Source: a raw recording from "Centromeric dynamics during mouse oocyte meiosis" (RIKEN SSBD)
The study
Confocal time-lapses of mouse oocytes in meiosis, covering SUMO, PIAS ligases, Sgo2 and PP2A at centromeres, and centromeric cohesion.

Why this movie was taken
It is one of several recordings of oocytes expressing tagged SUMO1, SUMO2 or SUMO3 in the conjugatable (gg) form; here SUMO2, going by the folder name. It was not chosen for what it shows. Left panel: fluorescence, a maximum projection of 10 planes 2.7 µm apart. Green is tagged SUMO2 ("NG" in the file name is probably the fluorescent tag); magenta is not named, but is probably H2B-mCherry (chromosomes). Right panel: transmitted light, middle plane only. Field 30 µm, 0.085 µm per pixel. There are 61 frames about 9.99 min apart, 0 to 599.7 min; 38 are missing and black, so events can fall in gaps. The stage at the first frame is not recorded and no treatment is stated. Whole-field jumps are probably re-centring. Images are smoothed, gamma 0.8, with one fixed contrast per channel for this movie; a weak channel can show mostly background. Bleaching is uncorrected, and projection hides depth.
Question the movie was meant to answer (inferred): where is tagged SUMO2 in the oocyte, relative to the chromosomes, and does this change over time?

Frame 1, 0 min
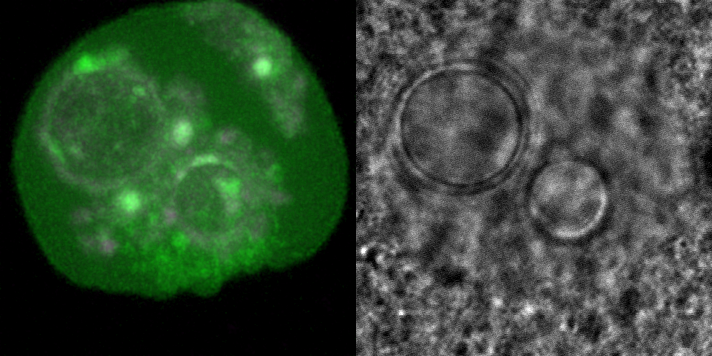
This is a fully grown or nearly grown mouse oocyte still in prophase I arrest, with its germinal vesicle intact. Tagged SUMO2 fills a nucleus nearly 30 µm wide and stops sharply at its edge, leaving the surrounding cytoplasm dark; this shows that the nuclear envelope still holds the pool in. Two smooth spheres in transmitted light, about 10 and 6 µm across, are nucleoli, and SUMO2 is weaker over them than in bright caps at their rims. The probable H2B signal is diffuse, forming faint shells around both nucleoli and strands reaching the nuclear periphery, so the bivalents have not condensed into separate bodies. Three compact foci carry SUMO2 together with chromatin signal; they are probably clustered pericentromeric heterochromatin, although other nuclear bodies are possible without a centromere marker. The scalloped nuclear border on one side may be a fold or early envelope remodelling.

In oocytes generally, Cdk1 activation breaks down the envelope, the bivalents condense, and a spindle aligns them before homologues separate at anaphase I, while Sgo2-PP2A protects centromeric cohesin. SUMO ligases such as PIAS attach SUMO to chromosomal proteins. Since this SUMO2 can be conjugated, the film asks where it goes once the nucleus opens: whether it disperses, or stays concentrated on chromosomes and their centromeres.

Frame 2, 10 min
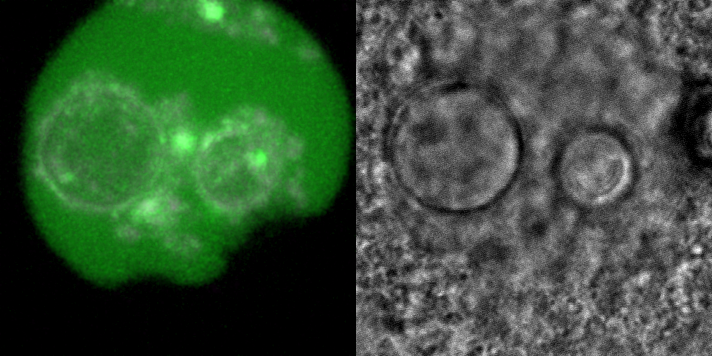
The germinal vesicle still holds its contents, but the nucleus has turned and changed shape, and its SUMO2 has redistributed. Both nucleoli, the outlying foci and the envelope indentation shift in the same sense, by roughly 10 to 30 degrees around the large nucleolus. This suggests that the nucleus turned largely as a unit, probably driven by cytoskeletal forces, with some internal rearrangement. The indentation is also deeper and smoother, which favours real envelope deformation. SUMO2 stays sharply excluded from the cytoplasm, so breakdown has not begun.

Nucleoplasmic SUMO2 is brighter and more even, while the granular pool near the indented border and the cap on the large nucleolus have faded. Release from local conjugates could feed the soluble pool, as could continued synthesis and import; a depth shift may contribute. The patch beside the small nucleolus has tightened into a focus, and the other chromatin-associated foci persist. The probable H2B signal still outlines the nucleoli, without separate condensed bivalents.

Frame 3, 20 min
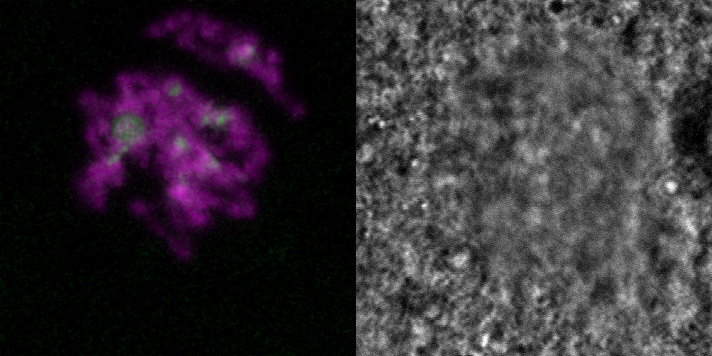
The oocyte has undergone germinal vesicle breakdown within this one interval, marking its resumption of meiosis, presumably driven by Cdk1. The soluble SUMO2 pool has left the nucleus and is now near background: spread through the much larger cytoplasm, it would be diluted more than tenfold. Both nucleoli have disassembled, leaving only a smooth, organelle-poor zone where the nucleus lay. The earlier envelope indentation was therefore probably a prelude to breakdown.

SUMO2 persists in several foci on chromatin, which suggests a bound, probably conjugated fraction. Clustered pericentromeres remain the likeliest sites; the rounder patch, nearly 3 µm across, could instead be a nucleolar remnant.

The probable H2B signal has changed from thin perinucleolar shells into thick, tangled strands, consistent with condensing bivalents, although loss of the SUMO2 haze also unmasks it. Most chromatin forms one mass about 16 µm wide, while a separate arc probably condensed from chromatin at the former nuclear periphery. Individual bivalents are not yet resolved.

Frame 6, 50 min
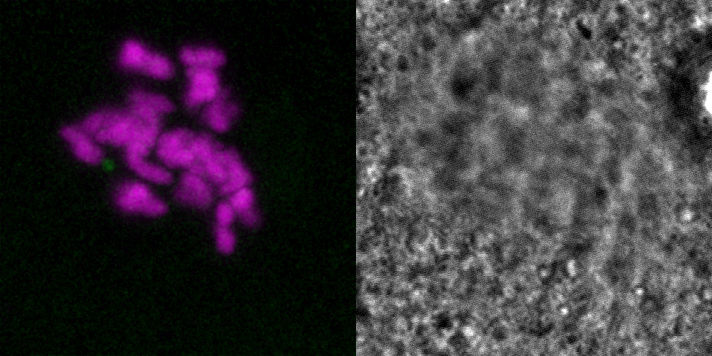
The oocyte has moved into early prometaphase I: its tangled chromatin has condensed into compact, brighter bodies. Several bivalents now stand apart as short rods or bilobed bodies, while the rest overlap in two central groups. The set still spreads over about 17 by 18 µm with no common axis, so it has not aligned. The organelle-poor zone persists around it, where a spindle would probably be assembling, though microtubules are unlabelled.

The chromatin-bound SUMO2 has dropped to roughly a third of its 20 min excess but has not gone: faint, patchy signal still coats many of the bivalents, clearly above the surrounding cytoplasm. Most of the bound fraction therefore turned over during condensation. SENP proteases may have removed it, or its modified proteins may have left the chromosomes; the compact foci have mostly given way to diffuse patches, so no centromeric pool stands out. One brighter SUMO2 focus, about 1 µm wide, lies between bivalents without chromatin signal. It may be what remains of the rounder patch, which would favour a nuclear-body or nucleolar remnant over a pericentromere, but the unseen 30 and 40 min frames leave its origin open.

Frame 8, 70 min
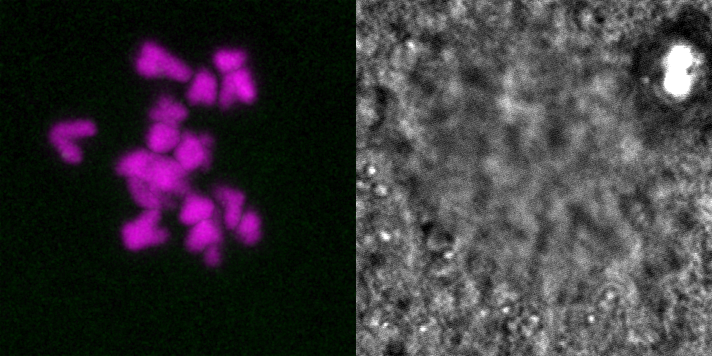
The oocyte remains in prometaphase I, and its bivalents are becoming individual bodies: the overlapping central groups have opened into thicker, shorter and brighter units with clear gaps between many of them. Condensin-driven compaction probably contributes, while early microtubules push and pull the bivalents apart. One V-shaped bivalent now lies a few micrometres from the rest, which suggests that forces act on bivalents separately, although rotation or depth changes could exaggerate its isolation. The set still spans about 18 by 19 µm without a plate, so congression has not produced alignment.

Most of the diffuse SUMO2 coat on the bivalents has now faded, and no focus remains in the gaps between them. One compact SUMO2 focus, about 0.6 µm wide and well above noise, sits on the V near the tip of one arm, with weaker patches on two or three other bivalents. The free focus of 50 min lay close to the outermost bivalents and may have shrunk and ended up on the V, or it may have dissolved while a separate chromosomal site kept its SUMO2; the unseen 60 min frame leaves this open. Mouse centromeres lie near chromosome ends, so the tip position is compatible with a pericentromere, but one focus without a centromere marker cannot establish it.

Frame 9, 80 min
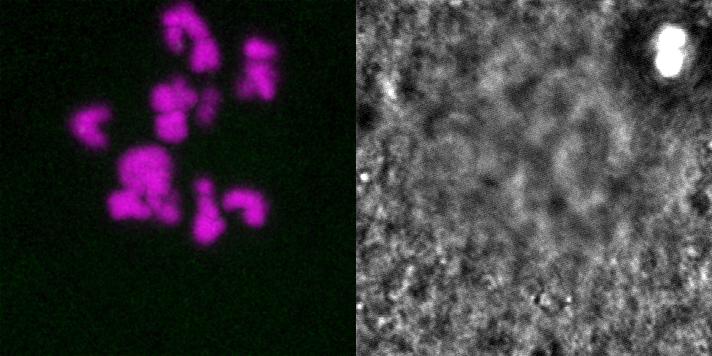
The oocyte is still in prometaphase I, and its bivalents have moved outward from one another instead of towards a plate. The string through the middle of the set has broken up, leaving a loose arc of bivalents around an off-centre, chromatin-free space roughly 8 µm wide, still within the organelle-poor zone. In other mouse oocytes, a growing microtubule ball pushes bivalents to its surface before biorientation; this space may be an early version of that, but microtubules are unlabelled and projection can distort the arrangement. Several bivalents now show open V, C or hook shapes, suggesting homologues still joined by chiasmata and bent or turned by local forces. One lower group still overlaps.

Tagged SUMO2 keeps a compact focus, about 0.5 µm wide, on the isolated V, so this site has persisted for at least 10 min; a second focus of similar size lies near an arm end of the hooked bivalent. Both rise well above noise, which supports a small SUMO2 pool at a few chromosomal sites, possibly pericentromeres. Most bivalents show no focus, so it is not a general property of the set.

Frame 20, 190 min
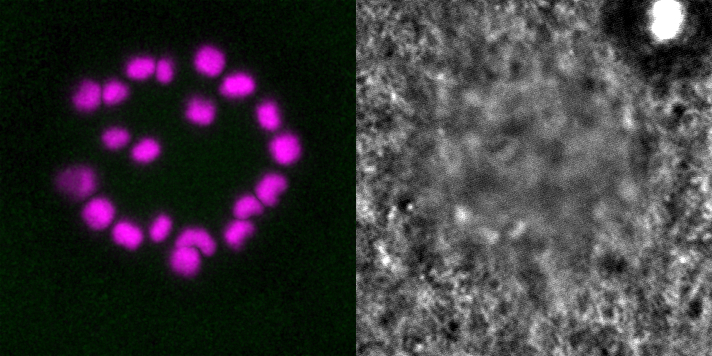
The oocyte has organized its bivalents into a ring, probably the prometaphase belt known from other mouse oocytes, in which bivalents collect around the equator of the still rounded spindle before they are stretched into biorientation [PMC12457643]. The overlapping groups have separated into about 20 compact bodies, matching the 20 bivalents expected and giving no sign that homologues have parted. Most sit on a circle nearly 20 µm across, which encloses a smooth, organelle-poor zone in transmitted light. This strengthens the microtubule-ball reading of the space at 80 min; the belt is apparently viewed down the spindle axis.

The V and hook shapes have mostly become ovals 2–3 µm long, through further compaction, bivalents turning end-on, or both. Three bodies inside the ring may lie at other depths or still be congressing. Because 110 min went unseen, individual paths and timing are unknown.

Tagged SUMO2 now forms a weak, even haze about 18 µm wide that fills the belt's interior and is ringed by a dimmer shell. It marks the spindle region rather than the bivalents, which are no brighter than the gaps between them and carry no clear focus. The haze may be soluble SUMO2 filling a space from which organelles are excluded, or SUMO2 loosely associated with the spindle.

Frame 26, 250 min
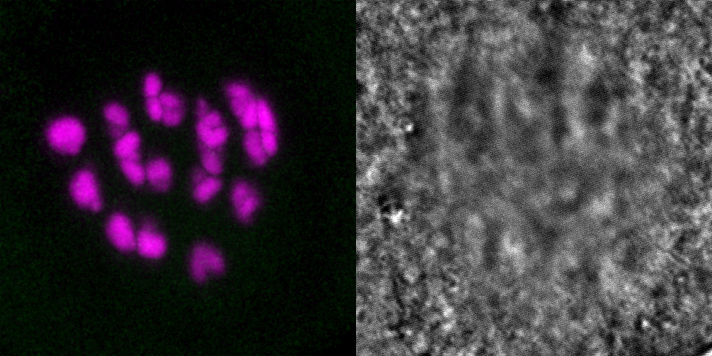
The oocyte is still in prometaphase I, but its bivalents have left the belt and are probably moving towards biorientation. The ring has broken up: several bivalents now lie across its former open centre, some overlapping in short chains. Many have changed from ovals into longer or two-lobed bodies, their long axes running roughly the same way. Kinetochore microtubules pulling homologues towards opposite poles, against chiasmata, would stretch bivalents like this. Faint parallel streaks in the organelle-poor zone run in a similar direction, so a spindle may be elongating along that axis. Spindle rotation, by changing the view of the belt, could also contribute, and 200–240 min went unseen.

The bivalents still spread over about 19 by 18 µm without a plate, and no two separating sets show that homologues have parted.

Tagged SUMO2 still forms no clear focus, even at the ends of stretched bivalents; one faint pale speck remains near noise.

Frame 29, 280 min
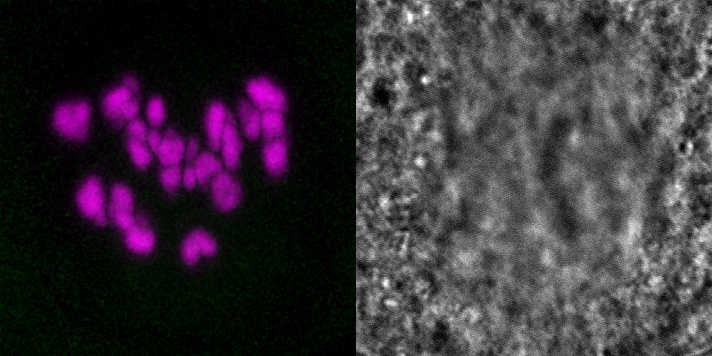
The oocyte is probably bringing bivalents towards a common equator, still within prometaphase I. By 270 min several had come side by side across the middle of the set, and by 280 min they form a bowed, nearly continuous row. Many remain elongated or two-lobed, with long axes running across the row. This is how bivalents would lie if opposing kinetochore microtubules were stretching homologues against their chiasmata, and it supports the biorientation reading at 250 min. Two small lobes lined up in the row may be one stretched bivalent, though projection could place separate ones there.

Alignment is incomplete: one bivalent stays at the side, while three on one flank and the V-shaped one remain several micrometres from the row. A belt tilting in view could also give this row-plus-outliers pattern. No two chromosome sets are parting, so anaphase has not begun.

Tagged SUMO2 remains undetectable on the bivalents, including their stretched ends, so biorientation brings no visible centromeric accumulation.

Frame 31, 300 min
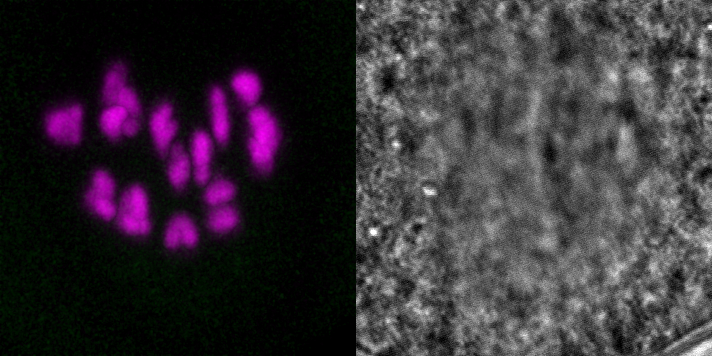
The oocyte is still in prometaphase I. Its bivalents are becoming more uniformly oriented but are not gathering into a plate. Many now point along roughly the same axis, and the most stretched are slender rods about 5 µm long, one pinched into two lobes. This further supports opposing kinetochore microtubules pulling homologues against their chiasmata. The 280 min row has opened into spaced bivalents, while others still curve around both flanks across about 20 by 16 µm. The row was therefore probably partly projection overlap or transient clustering, so I would weaken the earlier reading of a forming equator. A tilted belt remains possible.

Fewer than 20 bodies are distinguishable, probably because several overlap, especially in the thick flank groups. No two sets are parting.

The oocyte edge has entered the transmitted-light view while the chromosomes keep nearly the same field position. The chromosomes may be moving nearer the cortex, but a change in focal depth could also explain this.

Tagged SUMO2 remains undetectable on the stretched bivalents.

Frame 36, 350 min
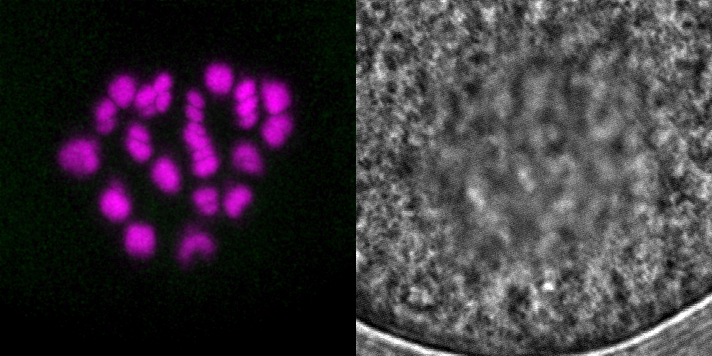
The oocyte has kept its homologues joined, but its bivalents no longer look stretched along a shared axis. Many were still slender or two-lobed at 310 min; by 350 min they are mostly ovals or round bodies 2–3 µm across, and roughly 20 can again be distinguished. The switch came while 320–340 min went unseen. The spindle has probably turned towards the viewing axis, so that bioriented bivalents are seen end-on; relaxed kinetochore pulling or lost attachments could also shorten them. Seen that way, this 20 by 17 µm spread could be a broad plate viewed face-on, or still a loose belt; projection cannot decide.

A few bivalents remain two-lobed, with sharp clefts that may mark boundaries between homologues or arms. A central column is probably several overlapping bivalents.

The oocyte edge now lies about 7 µm from the nearest bivalent, a few micrometres closer than before. This fits approach to the cortex, although focal depth could contribute.

Tagged SUMO2 still shows no chromosomal enrichment.

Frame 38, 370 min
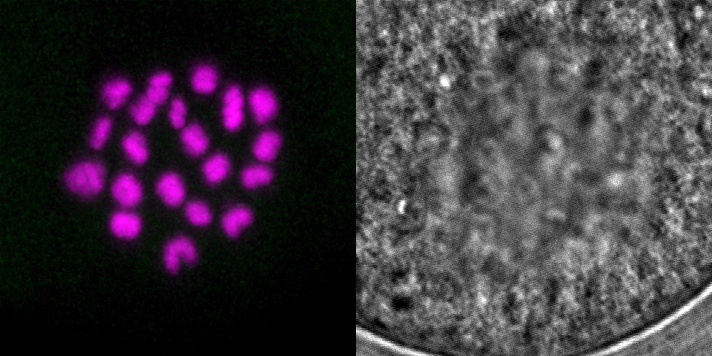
The oocyte has spread its bivalents into a more even disc without parting homologues. The central column has resolved into individual bivalents, and exactly 20 bodies can now be counted, matching 20 intact homologue pairs. They occupy the interior as well as the rim of a patch about 18 by 17 µm, unlike the earlier hollow belt. This favours a broad plate seen face-on, with bivalents bioriented along the viewing axis, although their depth spread is hidden. The horseshoe-shaped bivalent still lies at the edge, so alignment there may lag.

Most clefts seen at 350 min have vanished as the bivalents became smooth ovals. Those clefts were therefore probably seams between projected planes, and I withdraw them as evidence of homologue or arm boundaries.

The cortex remains about 7 µm from the nearest bivalent, showing no clear further approach. Tagged SUMO2 is still undetectable on the bivalents despite their clearer separation.

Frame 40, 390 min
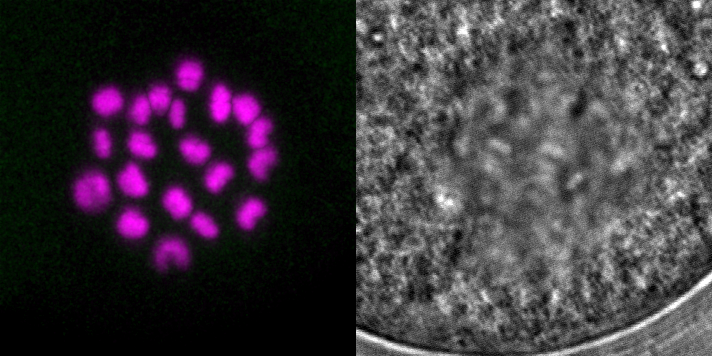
The oocyte has kept its 20 bivalents in much the same broad disc while turning it by roughly 10 degrees, with no sign of homologue separation. Most rim bivalents shift about 1 µm in the same rotational sense and keep their neighbours, which suggests a shared scaffold, presumably the spindle, turning near its long axis; rotation of the whole oocyte could do the same. The horseshoe-shaped bivalent does not follow, and bivalents on one flank have closed up, so some movement is individual.

The disc remains about 17 by 18 µm, consistent with a plate held face-on. The horseshoe and the large rim body look dimmer and blurrier, however, so they probably lie near or beyond the imaged depth, perhaps off the equator. Because this view is probably down the spindle axis, early parting of homologues would be hidden by projection.

The cortex is still about 7 µm away, and tagged SUMO2 remains undetectable on the bivalents.

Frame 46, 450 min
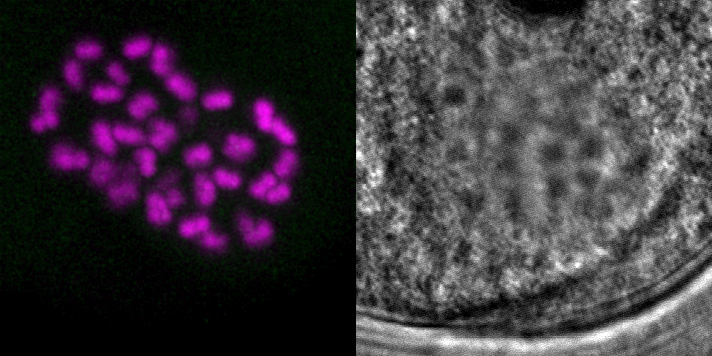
The oocyte has separated its homologues: anaphase I took place during the unseen 400–440 min. The 20 bivalents have become roughly 35 smaller, dimmer bodies, close to the 40 dyads expected if some overlap. They form two discs side by side, their centres about 11 µm apart, which argues against scattered separation. Separase probably cleaved arm cohesin and released the chiasmata. A tilted spindle would let both sets be seen face-on, which supports the earlier view down its axis.

Many bodies have a cleft or two lobes, as expected of sister chromatids still joined at protected centromeres, but projection seams can look the same. Faint bodies between and beside the sets may be laggards or simply lie at another depth.

A new dark line inside the oocyte edge, beside one set, could be the membrane withdrawing from the zona or a polar body forming; no furrow divides the sets.

Tagged SUMO2 forms no convincing focus on the dyads. Its broad haze persists, roughly 18 µm wide, but lies mainly over the set nearer the cortex and fades over the other, perhaps because that set sits at another depth or outside the organelle-poor zone.

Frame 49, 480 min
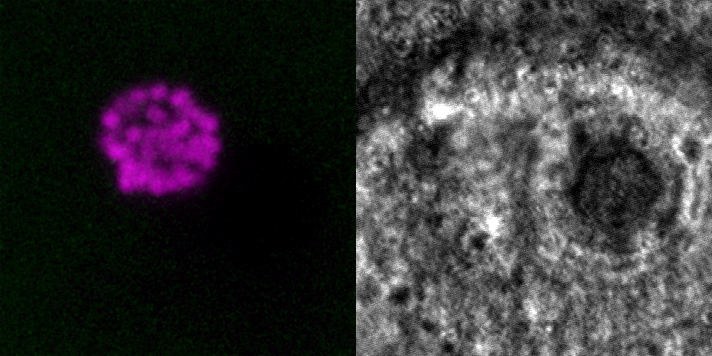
The oocyte has probably passed through late anaphase I towards telophase I: dyads that were well spaced at 450 min are now packed into one mass about 10 by 9 µm. A rim of roughly a dozen knobs, a few inner ones and hazy chromatin between them suggest one homologue set viewed nearly down the spindle axis, its dyads drawn together as they converge on a pole. This supports the separation reading, but 460 and 470 min went unseen. The partner set may have left the field or imaged depth, perhaps into a polar body, or lie directly above or below and add to the haze; no furrow or polar body is identifiable.

A round body about 7 µm wide now lies beside the chromatin, where the weak cytoplasmic fluorescence drops out. It may be a vacuole, an oil droplet from injection or an extracellular gap, or it may simply block light.

Tagged SUMO2 shows no enrichment on the clustered dyads, so exit from anaphase I has not visibly restored it.

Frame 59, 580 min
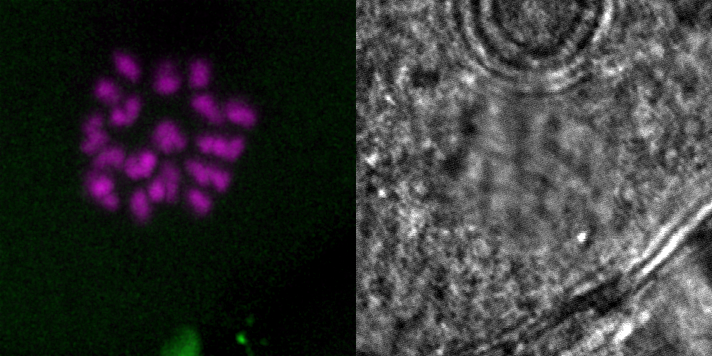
The oocyte has passed from telophase I into meiosis II without visibly decondensing its chromosomes, and SUMO2 returned to them briefly on the way. At 520 min, with the dyads still packed into one mass, about five to eight SUMO2 foci up to about 1 µm wide stand out on the chromatin; at 480 min there were none as distinct, and at 550 min they have gone. The foci are fewer than the dyads and may be clustered pericentromeres. Dephosphorylation and renewed SUMO ligation at meiotic exit, undone as Cdk1 rises again, would fit so short a pulse; the timing is clear only to within the unseen frames on either side.

At 550 min the dyads overlap and scatter irregularly; by 580 min they form a rounder array of about 20 separable bodies about 15 µm across, with several inside its rim and an organelle-poor zone beneath, probably a prometaphase II belt or face-on metaphase II plate. Many are two-lobed, as expected of sisters held by protected centromeric cohesin. The count strengthens the reading that anaphase I separated homologues.

A very bright SUMO2 body, about 5 µm long, with smaller puncta, is present at the oocyte edge from 520 min and lacks chromatin. It is probably midbody material: in a sister oocyte a similar body forms between the parting sets and is then caught between egg and polar body. The round body's strong concentric rings favour an oil droplet.

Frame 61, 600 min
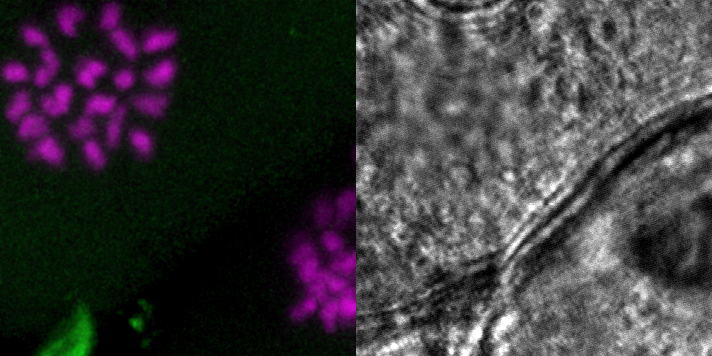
The oocyte has kept about 20 dyads in a face-on array nearly 15 µm across, with bodies still filling its interior. This fits a metaphase II plate or late prometaphase II, although depth is hidden. There are no signs of sister separation; in other mouse eggs, Emi2 restrains the APC/C until fertilization.

The missing homologue set has probably been found. A second, tighter cluster of condensed chromosomes, about 12 µm long and cut off by the field limit, lies beyond the oocyte edge, most likely in the first polar body. Closely paired boundary lines, with no thick zona between them, suggest apposed membranes after cytokinesis. A shift in the field exposed the cluster, so extrusion happened earlier, unseen; a neighbouring oocyte is less likely.

Tagged SUMO2 is undetectable on either set. The bright SUMO2 body stays at the oocyte edge, over 20 µm from the second cluster, so it is not associated with the polar-body chromosomes. A midbody remnant is the likelier identity: in mouse eggs the remnant is held between egg and polar body, outside both [PMC10654508], and similar bodies lie at that boundary in sister oocytes. Without a midbody marker, debris cannot be ruled out.

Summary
The oocyte released its nuclear SUMO2 pool, condensed its bivalents and completed meiosis I. At 0–10 min the germinal vesicle still held SUMO2, and the probable H2B signal outlined the nucleoli. The envelope broke down between 10 and 20 min, presumably driven by Cdk1; the soluble pool dispersed and the nucleoli disassembled. Bivalents condensed by 50 min and opened around a hollow, then formed a belt of about 20 by 190 min. They became stretched and similarly oriented at 250–300 min, consistent with opposing kinetochore microtubules pulling homologues against their chiasmata. By 370–390 min, 20 bivalents filled a disc, probably a plate seen down the spindle axis. Homologues separated unseen between 390 and 450 min, probably after separase cleaved arm cohesin. One set was compact at 480–520 min, with SUMO2 foci on it at 520 min, and reopened into about 20 dyads by 580 min, in meiosis II. At 600 min a second condensed set lay beyond the oocyte edge, probably in the first polar body. The spindle was never labelled, so its behaviour is inferred.

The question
The movie answers this largely: SUMO2's place changes with meiotic stage. At 0 and 10 min it fills the nucleus and concentrates in perinucleolar caps and chromatin-associated foci. At 20 min the soluble pool has gone but foci remain on chromatin. At 50 min a faint patchy coat persists on many bivalents, with one chromatin-free focus; at 70–80 min one or two compact foci sit on single bivalents. From 190 to 450 min I saw no general enrichment on bivalents or dyads, only a haze about 18 µm wide over the spindle region. At 520 min about five to eight foci return to the packed dyads and are gone by 550 min. A bright SUMO2 body at the oocyte edge from 520 min is probably midbody material. Other SUMO2 oocytes in the set also regain chromosomal SUMO2 after anaphase I, but one keeps foci on its bivalents throughout meiosis I, so their absence here may reflect expression level or sensitivity. Without a centromere marker or conjugation-deficient control, neither pericentromeric identity nor conjugation is established.

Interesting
1. SUMO2 returned to the chromosomes between the divisions, at 520 min but not 550 min. A falling Cdk1 window may allow SUMO ligation at centromeres, when cohesion must survive into meiosis II. I am confident of the foci, less so of their site. Test with a centromere marker, faster imaging, and PIAS or SENP inhibition.

2. The SUMO2 body at the oocyte edge may be the midbody remnant. In a sister oocyte a similar body appears between the parting sets and ends up between egg and polar body, and a SUMO1 oocyte also has one near its edge. Confidence is moderate, since its birth was not filmed here and aggregated tag is possible. Test with MKLP1 and conjugation-deficient SUMO2.

3. SUMO2 redistributed before breakdown: granules near the indented envelope and the large nucleolar cap faded by 10 min while the nucleoplasm brightened. Deconjugation may precede envelope opening. Confidence is low, since the nucleus also turned. Test with rapid 3D imaging and SENP inhibition.

4. A horseshoe-shaped bivalent stayed at the rim at 370–390 min and did not follow the disc's rotation, yet homologues had separated by 450 min. Its attachment may have lagged, and the checkpoint may have tolerated this. I am fairly sure of its distinct behaviour, but not of misalignment. Test with kinetochore, tubulin and Mad2 markers in 3D.

